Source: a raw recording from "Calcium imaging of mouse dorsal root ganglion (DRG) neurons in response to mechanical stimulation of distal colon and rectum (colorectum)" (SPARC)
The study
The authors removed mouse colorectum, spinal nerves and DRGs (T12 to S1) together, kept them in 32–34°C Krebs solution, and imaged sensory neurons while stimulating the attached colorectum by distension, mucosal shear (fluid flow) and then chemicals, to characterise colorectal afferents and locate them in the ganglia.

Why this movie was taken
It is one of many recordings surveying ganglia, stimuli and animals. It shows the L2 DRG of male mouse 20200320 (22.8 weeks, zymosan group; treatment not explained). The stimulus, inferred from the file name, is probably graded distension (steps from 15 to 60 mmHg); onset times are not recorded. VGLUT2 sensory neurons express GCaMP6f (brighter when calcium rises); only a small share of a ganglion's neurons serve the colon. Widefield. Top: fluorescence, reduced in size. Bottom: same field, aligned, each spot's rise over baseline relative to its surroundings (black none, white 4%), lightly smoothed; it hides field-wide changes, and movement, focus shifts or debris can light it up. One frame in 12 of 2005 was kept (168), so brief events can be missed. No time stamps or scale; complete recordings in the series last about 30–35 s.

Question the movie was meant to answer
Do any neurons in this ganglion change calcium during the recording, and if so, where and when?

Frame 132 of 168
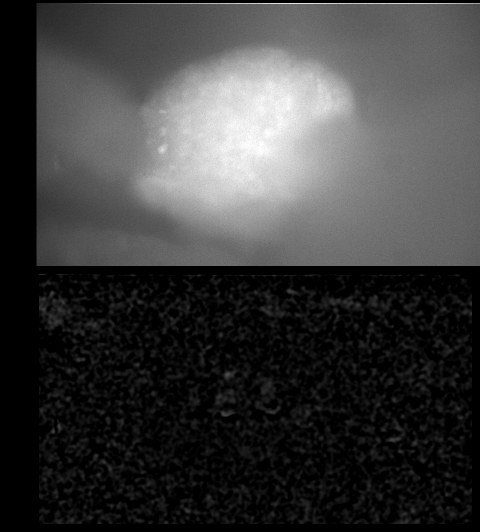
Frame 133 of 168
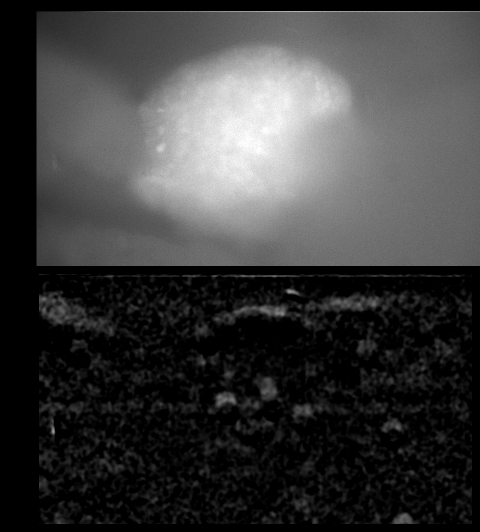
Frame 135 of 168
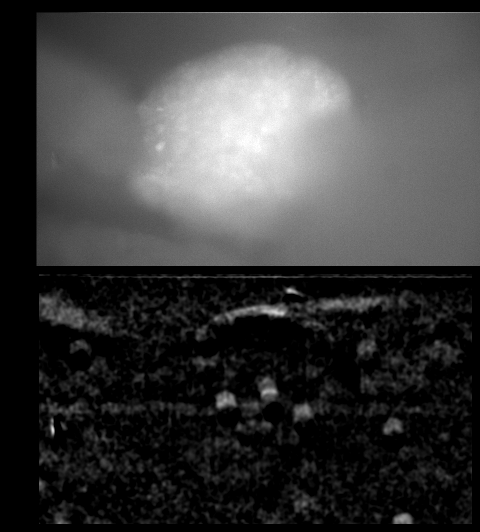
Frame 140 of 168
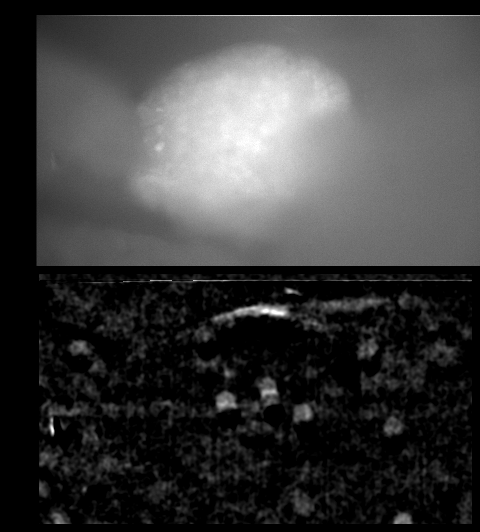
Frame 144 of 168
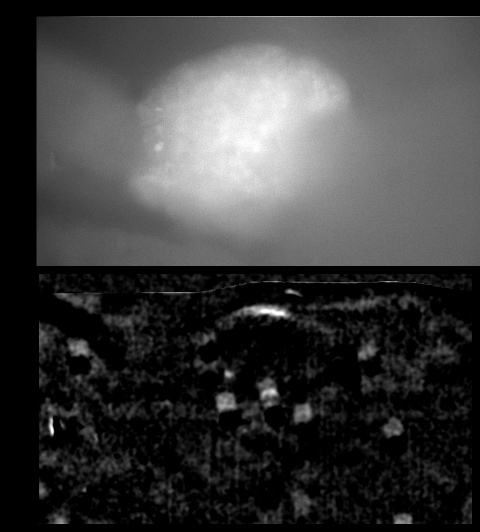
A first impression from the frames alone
One soma ramps up slowly through the largest pull and stays lit through the recoil. Seen: the spot is near 1.5% at the onset of the pull, climbs for about 3 s to roughly 4-4.5% while larger shadowed patches nearby barely change, sags slightly, keeps its signal through the fast recoil (157-158), then decays smoothly to noise. It was not lit clearly in the two smaller pulls. Known: spike-driven calcium summates at modest rates and clears over a second or more. Inference: the cell integrates sustained firing. It could be a high-threshold, slowly adapting colonic afferent, a soma or stem axon excited directly by traction, or a cell with its own bouts; the notes say it also fires before displacement in other recordings, which favours ongoing activity. The ramp runs in parallel with the tissue creep, so traction deserves a direct test.

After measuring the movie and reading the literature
Slow ramp is real, probably not pull-driven
One nerve cell in a mouse sensory ganglion really did brighten slowly during the strongest pull of one recording, but it did not start a response to the strongest pull in three other recordings and often brightened outside pulls, so it probably fires irregular bursts of its own, although what triggers them was not tested.

What could not be tested comes first: there is no pressure trace, calcium-insensitive channel, full-rate data or nerve manipulation, so the cause of this cell's activity is inferred.

The slow brightening itself is real. A soma-sized spot in the L2 ganglion rises from frame 132, climbs for about 17 kept frames, peaks at frame 149 and fades after recoil. Its peak is 2.8% over the spot and 3.6% at the brightest pixel, below the stated 4-4.5%. With the tissue back near its start position it is still 1.5% brighter (z 6.5), while dust patches have collapsed. A bright speck elsewhere gives a larger value in that comparison, but as a paired bright-dark shift pattern.

The link with the pull fails as a reliable rule. The same cell is clearly active in 4 of 5 other movies of this ganglion; in the fifth it cannot be told from control sites. A response starting with the largest pull occurs in 0 of 3 other distension movies: two are silent then, and in the third the burst began 11 kept frames earlier and faded as the pull deepened. Across four distension movies, 12 of 22 onset steps fall in pulls, where 12.4 are expected by time alone. Pooled activity is not enriched in pulls (p=0.31) or in the largest pull (p=0.15).

The test had limits. Simulated 1% responses in three or four of four largest pulls were always found, in two of four 83% of the time, but in one of four only 28%. So a dependable response is ruled out and a one-off is not. Evidence on the other side: one movie, Lyr2_5d, is enriched in pulls (p about 0.02, uncorrected), the main movie leans that way for its largest pull (p=0.08), and a second cell rises in the same pull.

The best reading is a neuron with intermittent bursts, one of which overlapped the strongest pull (about 75%). Direct traction is unlikely: the same 18-pixel pull accompanied a falling signal in Lyr1_2d. Contraction-driven or flow-driven firing remains possible, since the biggest bursts came in one of two shear movies. The ramp needs no special mechanism: the source group reports summation above 0.5 Hz, and small summed inputs fit it, although keeping one frame in 12 could also smooth separate spikes together.

Spontaneous activity of DRG neurons in inflammation is known (PMC11017743). What is left is one cell in one mouse, and a modest lesson: a single sweep would have labelled it high-threshold, and repeats do not support that label.

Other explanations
1. Stimulus contributed in this one sweep, through an unreliable or sensitised high-threshold colonic afferent (about 12%). For: strongest here in the last, probably 60 mmHg, step; p=0.08; cell A co-rises. Against: absent in 2 of 3 other largest pulls, begun before it in the third; 10 of 22 onsets outside pulls. A one-off response is below the test's power.
2. Direct traction on soma or stem axon (about 4%). For: parallels creep here, r=0.86. Against: r=-0.77 in Lyr1_2d with an 18-px pull; bursts in near-still tissue; first step precedes movement by one frame (weak).
3. Contraction-driven or delayed flow-driven firing (about 7%). For: one of two shear movies has the biggest bursts (2.9%). Against: the other shear movie shows none. Neither motility nor flow timing is recorded.
4. Movement, focus or dust artefact (about 2%). For: up to 18 px movement; speck dipole shows such artefacts exist. Against: survives recoil, and the cell lights in still movies where 0 of 32 control windows match it.
Comparison cells A, B, C: no significant pull excess (p=0.68, 0.84, 0.96), though A is high in the largest pull in 2 of 4 movies. No natural pull-locked cell was found as a positive control; only injected responses were.

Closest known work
Nearest: PMC11017743 (opened by search terms, not in full): spontaneous calcium activity in L4 DRG neurons in an inflammatory pain model, mostly blocked by lidocaine between paw and ganglion. Same kind of activity; differs in being in vivo, paw inflammation, GCaMP6s.
PMC7991386 (opened, most read): same lab, method and stimulus; summation above 0.5 Hz explains slow ramps. Differs: no spontaneous or repeat-to-repeat unreliable cell in the parts read.
PMC6513768 (opened by search terms): same method, L5-S1; transients return in 1-2 s and summate above 0.5 Hz; evoked responses only in passages read.
PMC3791392 (opened by search terms): maintained stretch gives ongoing calcium discharge in mouse colonic afferent endings; differs in site and in being stretch-driven.
Left as new: only that 1 L2 cell, in this isolated colon-ganglion preparation, bursts without reliable relation to pulls.

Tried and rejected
Fixed-position trace in the top panel: hides the ramp because the soma shifts 3-4 px. A 21-frame rhythm in the blips: three weak events only, not pursued. Tuning to the largest step: fails in 3 other distension movies. My earlier reading of a weak event in Lyr1_3s_S: withdrawn, 13 of 32 control windows are as bright. My earlier pooled p=0.21 for all pulls omitted the first, invisible step in the main movie and the exact edges; with all four steps p=0.31. The first step's time in the main movie is inferred from the later spacing. Saline or other-animal controls were not opened.

